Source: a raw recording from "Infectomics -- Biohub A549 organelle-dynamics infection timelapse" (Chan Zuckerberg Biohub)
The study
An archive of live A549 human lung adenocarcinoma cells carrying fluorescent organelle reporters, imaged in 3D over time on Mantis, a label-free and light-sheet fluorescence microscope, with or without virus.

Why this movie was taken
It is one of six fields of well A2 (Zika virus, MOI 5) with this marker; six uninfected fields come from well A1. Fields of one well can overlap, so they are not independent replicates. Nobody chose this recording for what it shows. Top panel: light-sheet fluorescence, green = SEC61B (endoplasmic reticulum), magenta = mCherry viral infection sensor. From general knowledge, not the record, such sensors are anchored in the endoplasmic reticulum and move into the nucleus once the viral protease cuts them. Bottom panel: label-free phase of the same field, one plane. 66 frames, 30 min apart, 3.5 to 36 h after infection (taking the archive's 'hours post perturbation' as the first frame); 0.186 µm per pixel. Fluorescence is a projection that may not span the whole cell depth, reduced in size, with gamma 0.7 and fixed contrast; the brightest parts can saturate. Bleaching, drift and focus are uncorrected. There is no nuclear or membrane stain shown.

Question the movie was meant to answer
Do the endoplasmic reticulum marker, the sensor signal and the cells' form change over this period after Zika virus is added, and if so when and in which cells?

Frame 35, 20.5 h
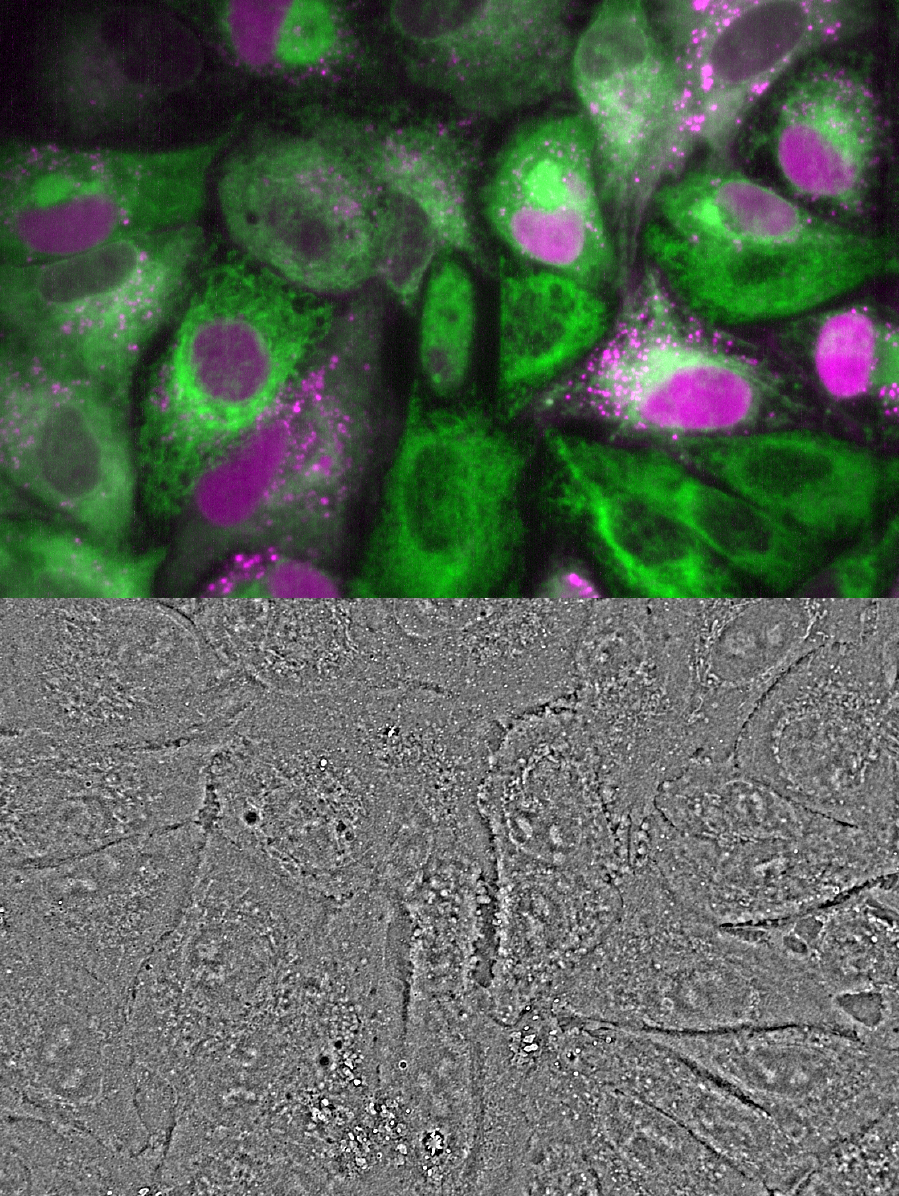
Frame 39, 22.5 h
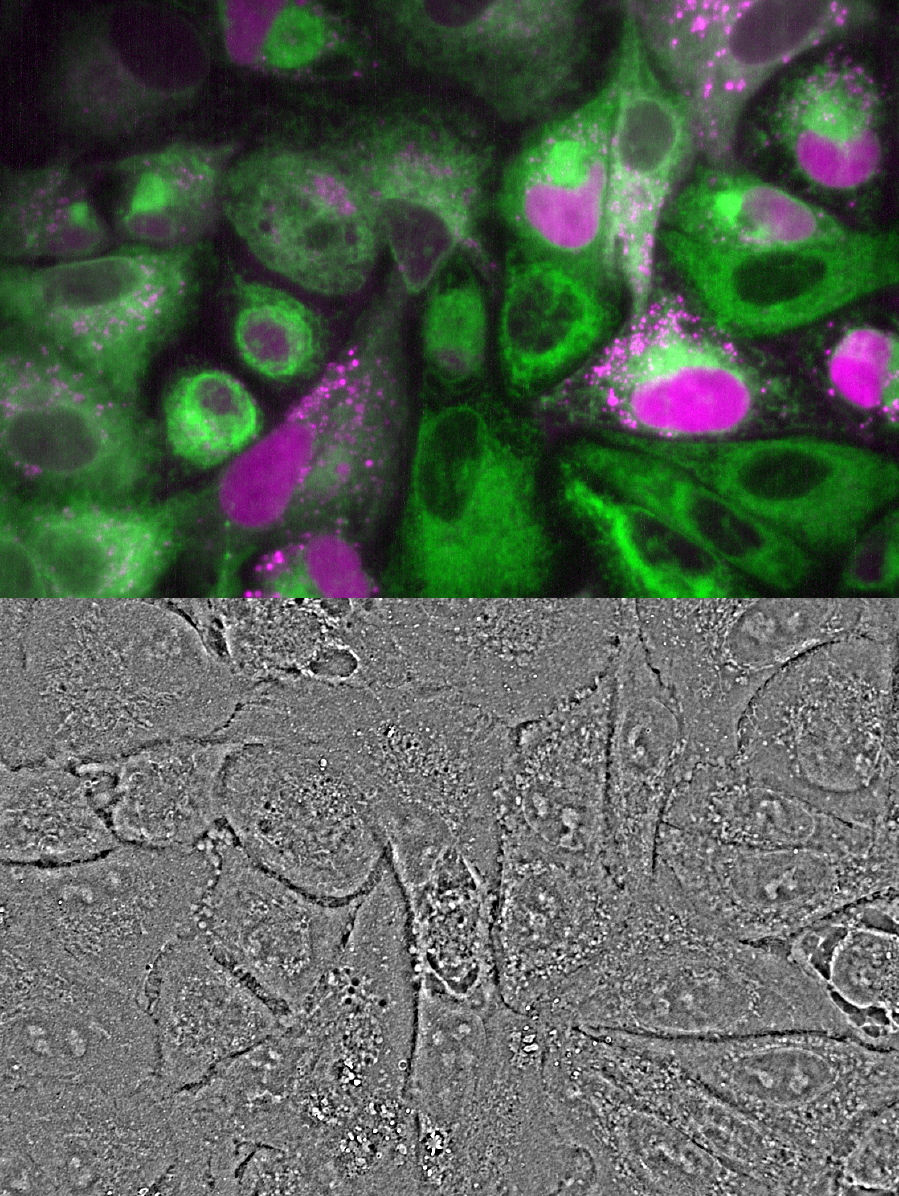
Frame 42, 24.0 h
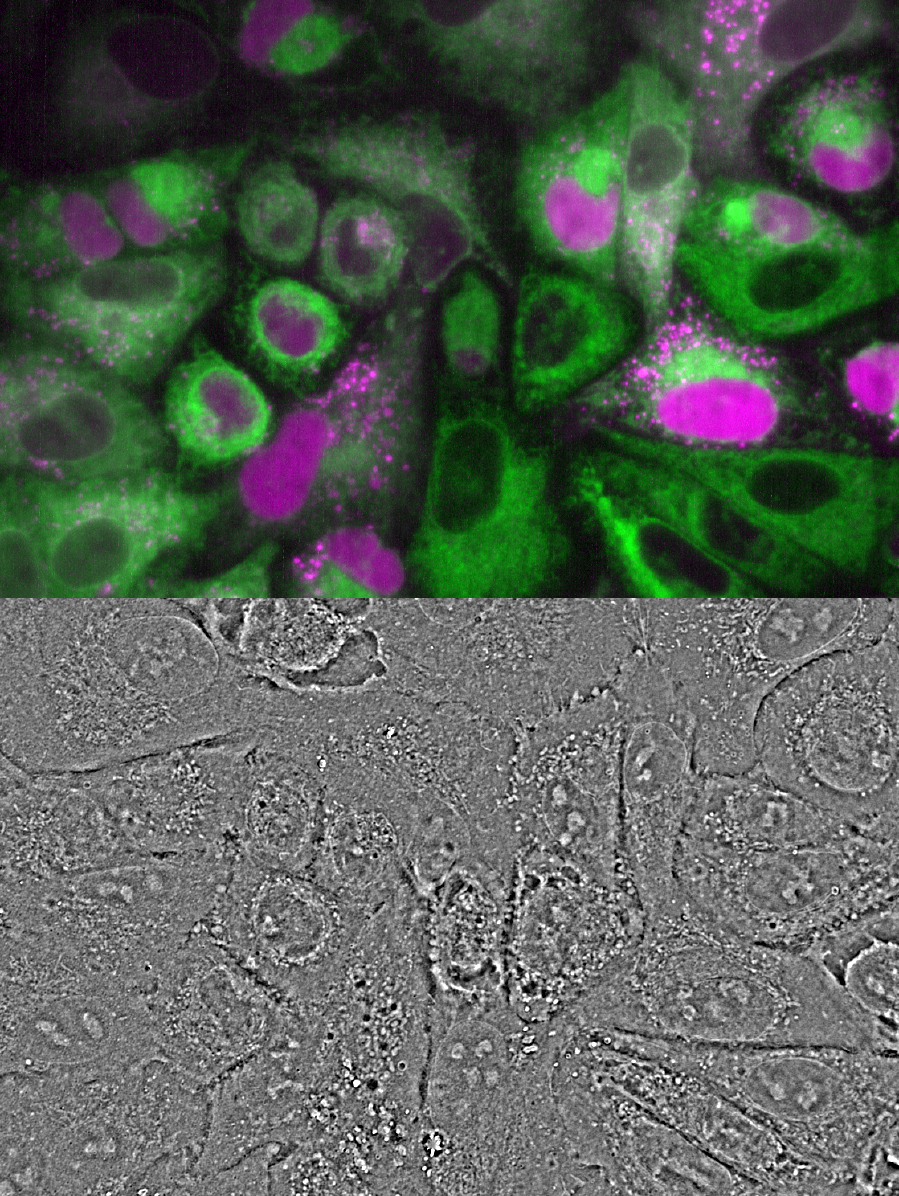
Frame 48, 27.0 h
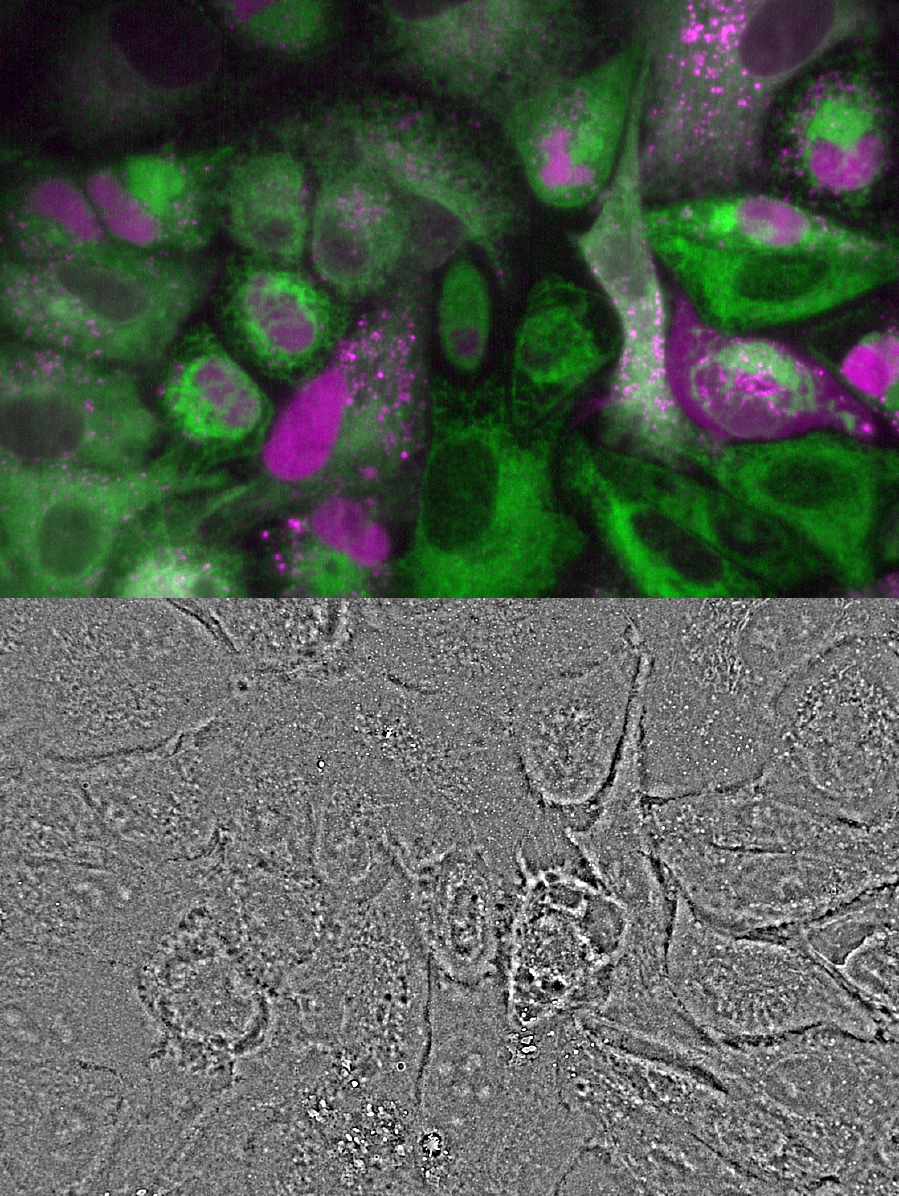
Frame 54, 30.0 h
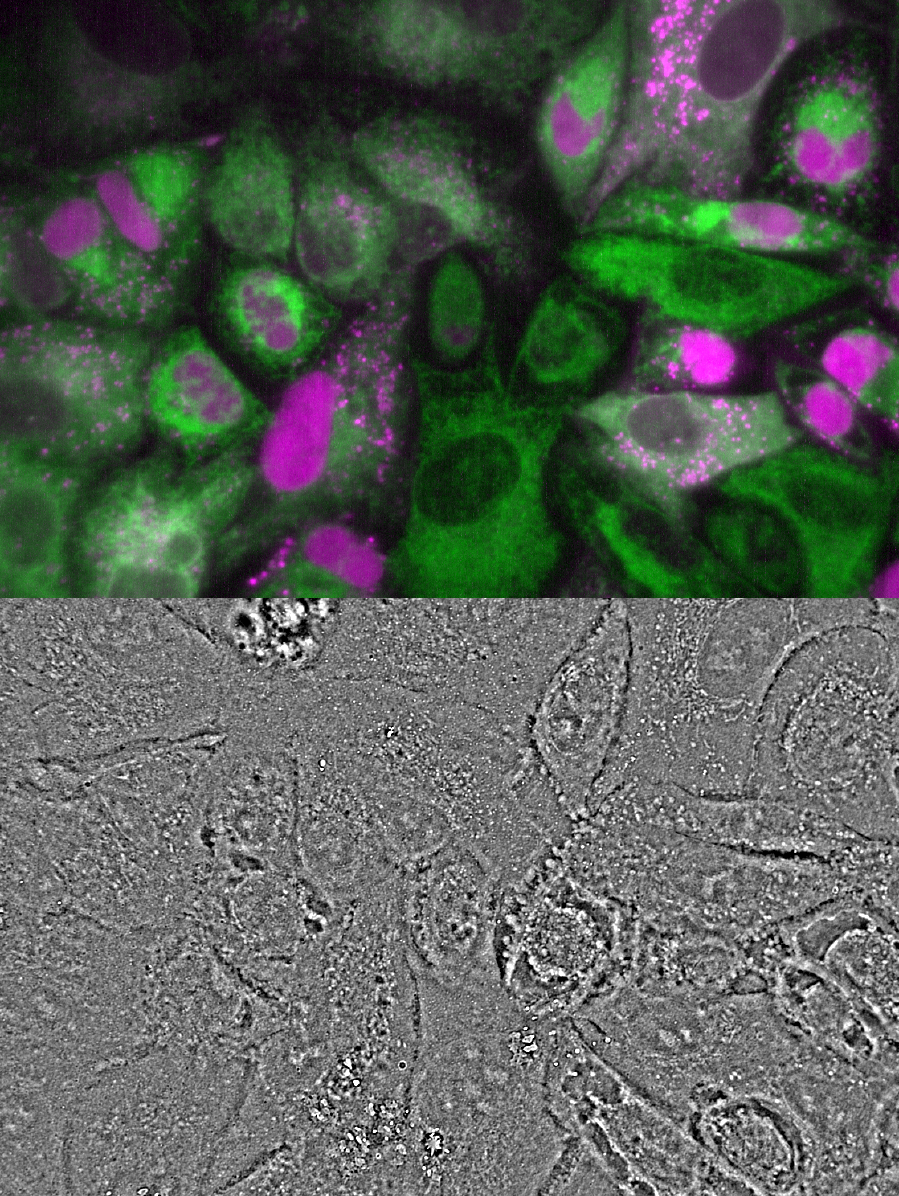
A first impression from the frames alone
A discrete mCherry-filled body appears at one end of a cell described as having almost no sensor. My notes call this cell sensor-poor and give it no reporter change. From about 22 to 23 h a round, SEC61B-poor body with smooth mCherry sits at its lower end. It is clearest near 25.5 h, is still there at 28.5 h, and only a trace remains near 31 h. It moves with the cell, and its signal is smooth, unlike the small bright puncta elsewhere. It could be a displaced small nucleus or nuclear lobe that has imported cleaved sensor, which would make this cell a late reporter. It could also be material engulfed from a sensor-positive neighbour, or part of a neighbour lying over or under it. Each reading changes how sensor-poor cells should be scored.

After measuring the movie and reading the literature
The odd body is probably the cell's nucleus
A dim red blob at one end of one Zika-exposed cell that seemed to lack the infection sensor is probably that cell's own nucleus, pushed aside and holding a little cut sensor from about 15-16 hours, which would make it a faint reporter rather than a non-reporter; no DNA stain or depth view was available to prove it.

Three tests that would settle this cannot be run on these movies: a DNA stain, a depth section and a lysosomal marker. What follows concerns one body in one cell.

The first reader saw a smooth mCherry body at the lower end of an SEC61B-rich, apparently sensor-poor cell. It is real. At 25 h its red is 121 against 33 in the cell's cytoplasm and its green 64 against 236, so it is not bleed-through.

Its start was misdated. Followed backward with each mask required to touch the last, it is kept in 15 of 15 frames from 22 h to 15 h; at 17-18 h it is a green-poor region 18-19 µm long. One link, at 18-18.5 h, is weak (overlap 0.32). From 21 to 32 h it moves with the cell (step correlation 0.93 and 0.88). Stage drift is under 4 px, but the single comparison nucleus also correlates, 0.62 and 0.42, so some motion is shared.

I infer, at about 78%, that the body is this cell's nucleus or its sampled part, holding a little cleaved sensor. Its red rises from near the cytoplasmic level to more than three times it, and its onset is close to that of other red nuclei. A detector for compact, red-rich, green-poor bodies gave 27 lasting tracks in three infected fields (15, 2, 10), this body among them, and 0 in two uninfected fields. All infected fields are one well. One brighter cell can be followed from a large nucleus to a compact one beside an SEC61B mass.

Against this, the body is the dimmest of the 27 (88; next 174) and unusually small: only 2 of the other 26 end at 37 µm2 or less. Nucleoli were not resolved.

Projection matters. Area jumps between adjacent frames with little change in brightness, so a moving slab could produce the apparent shrinkage and the fading after 32 h, and an overlap in depth is disfavoured, not excluded. Cleavage by viral protease and displacement by ER are untested here.

The record reports nothing on it. The nearest paper opened, PMC9640912, already shows nuclear translocation of such a sensor in live dengue-infected cells; PMC13288479 shows one-sided replication vesicles and ER in infected A549 cells. What is left is one faint example, with a practical caution: scoring by absolute brightness could miss such cells, though how often is unknown from one case.

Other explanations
1. A lobe or fragment of this cell's nucleus, the rest out of the slab (about 11%). For: small size. Against: continuous trace from a longer body, no second clear nuclear void seen. It still makes the cell a reporter.

2. Neighbour's nucleus or cytoplasm over or under the cell (about 5%). For: projection; some shared motion across the field. Against: co-motion of 0.85-0.93, dark gap to red neighbours; the lower neighbour's nucleus is separately seen and nearly unlabelled, R 2-11. A depth section is missing.

3. Engulfed reporter-positive material or a lysosome (about 4%). For: smooth and round late on, dimmer than any other track. Against: already an elongated region at 16-18 h, no entry event in the frames viewed. LAMP1 is missing.

4. Bleed-through or display artefact (about 2%). Against: red is highest where green is lowest; onset precedes the black-point shift at frame 31.

Loss after 32 h is unresolved: plane change, lifting by the spreading neighbour, leakage or degradation. Oval green falls 151 to 132 between 31.5 and 32 h and its mask is unreliable from 32.5 h.

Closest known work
Nearest: PMC9640912 (opened), FlavER, an ER-anchored, protease-cleaved NLS reporter with an ER marker. Nuclear signal from about 8 h, half-maximum about 14 h in dengue-infected U2OS, no rise in mock; also cleaved by Zika protease. Same: reporter principle, nuclear rise. Differs: construct, cell line, virus in the time-lapse. Left as new: only one faint example in a Zika-exposed A549 cell.

PMC13288479 (selected passages opened): in A549 and neural progenitors, Zika and West Nile replication vesicles and modified ER cluster on one side of the nucleus. Same: one-sided ER. Differs: fixed cells, no sensor, no displaced small nucleus in the passages read.

PMC10754076 (abstract; keyword read in a check gave no match): host ER concentrated in perinuclear compartments, live.

PMC7708840 (not opened; abstract): Zika-induced dense tubular matrix in central ER.

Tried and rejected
Bleed-through, rejected. Stage drift as the cause of co-motion, rejected by debris. Overlying neighbour, disfavoured only. Otsu tracking in a check (frames 31-34 include cytoplasm, frames 43-46 clipped) replaced by checks. Phase overlay contour in a check was set too high and is not used. Detector hit totals in a check (90, 15, 45 against 0, 1) count repeated cells and were replaced by tracks. A check crashed and was rerun as a check. Body area as a measure of shrinkage, rejected: it jumps between adjacent frames. ER one-sidedness as a test: the ring around each body includes space outside the cell, and the detector itself requires green beside the body, so the max/min figures in a check are not used as evidence. Pooled blob areas in a check mix thresholds and do not settle the plane change. The right-hand cell as a second faint reporter: nuclear red 8-12 (13-17 h) to 22-29 (19-25 h), across the black-point shift, suggestive only.

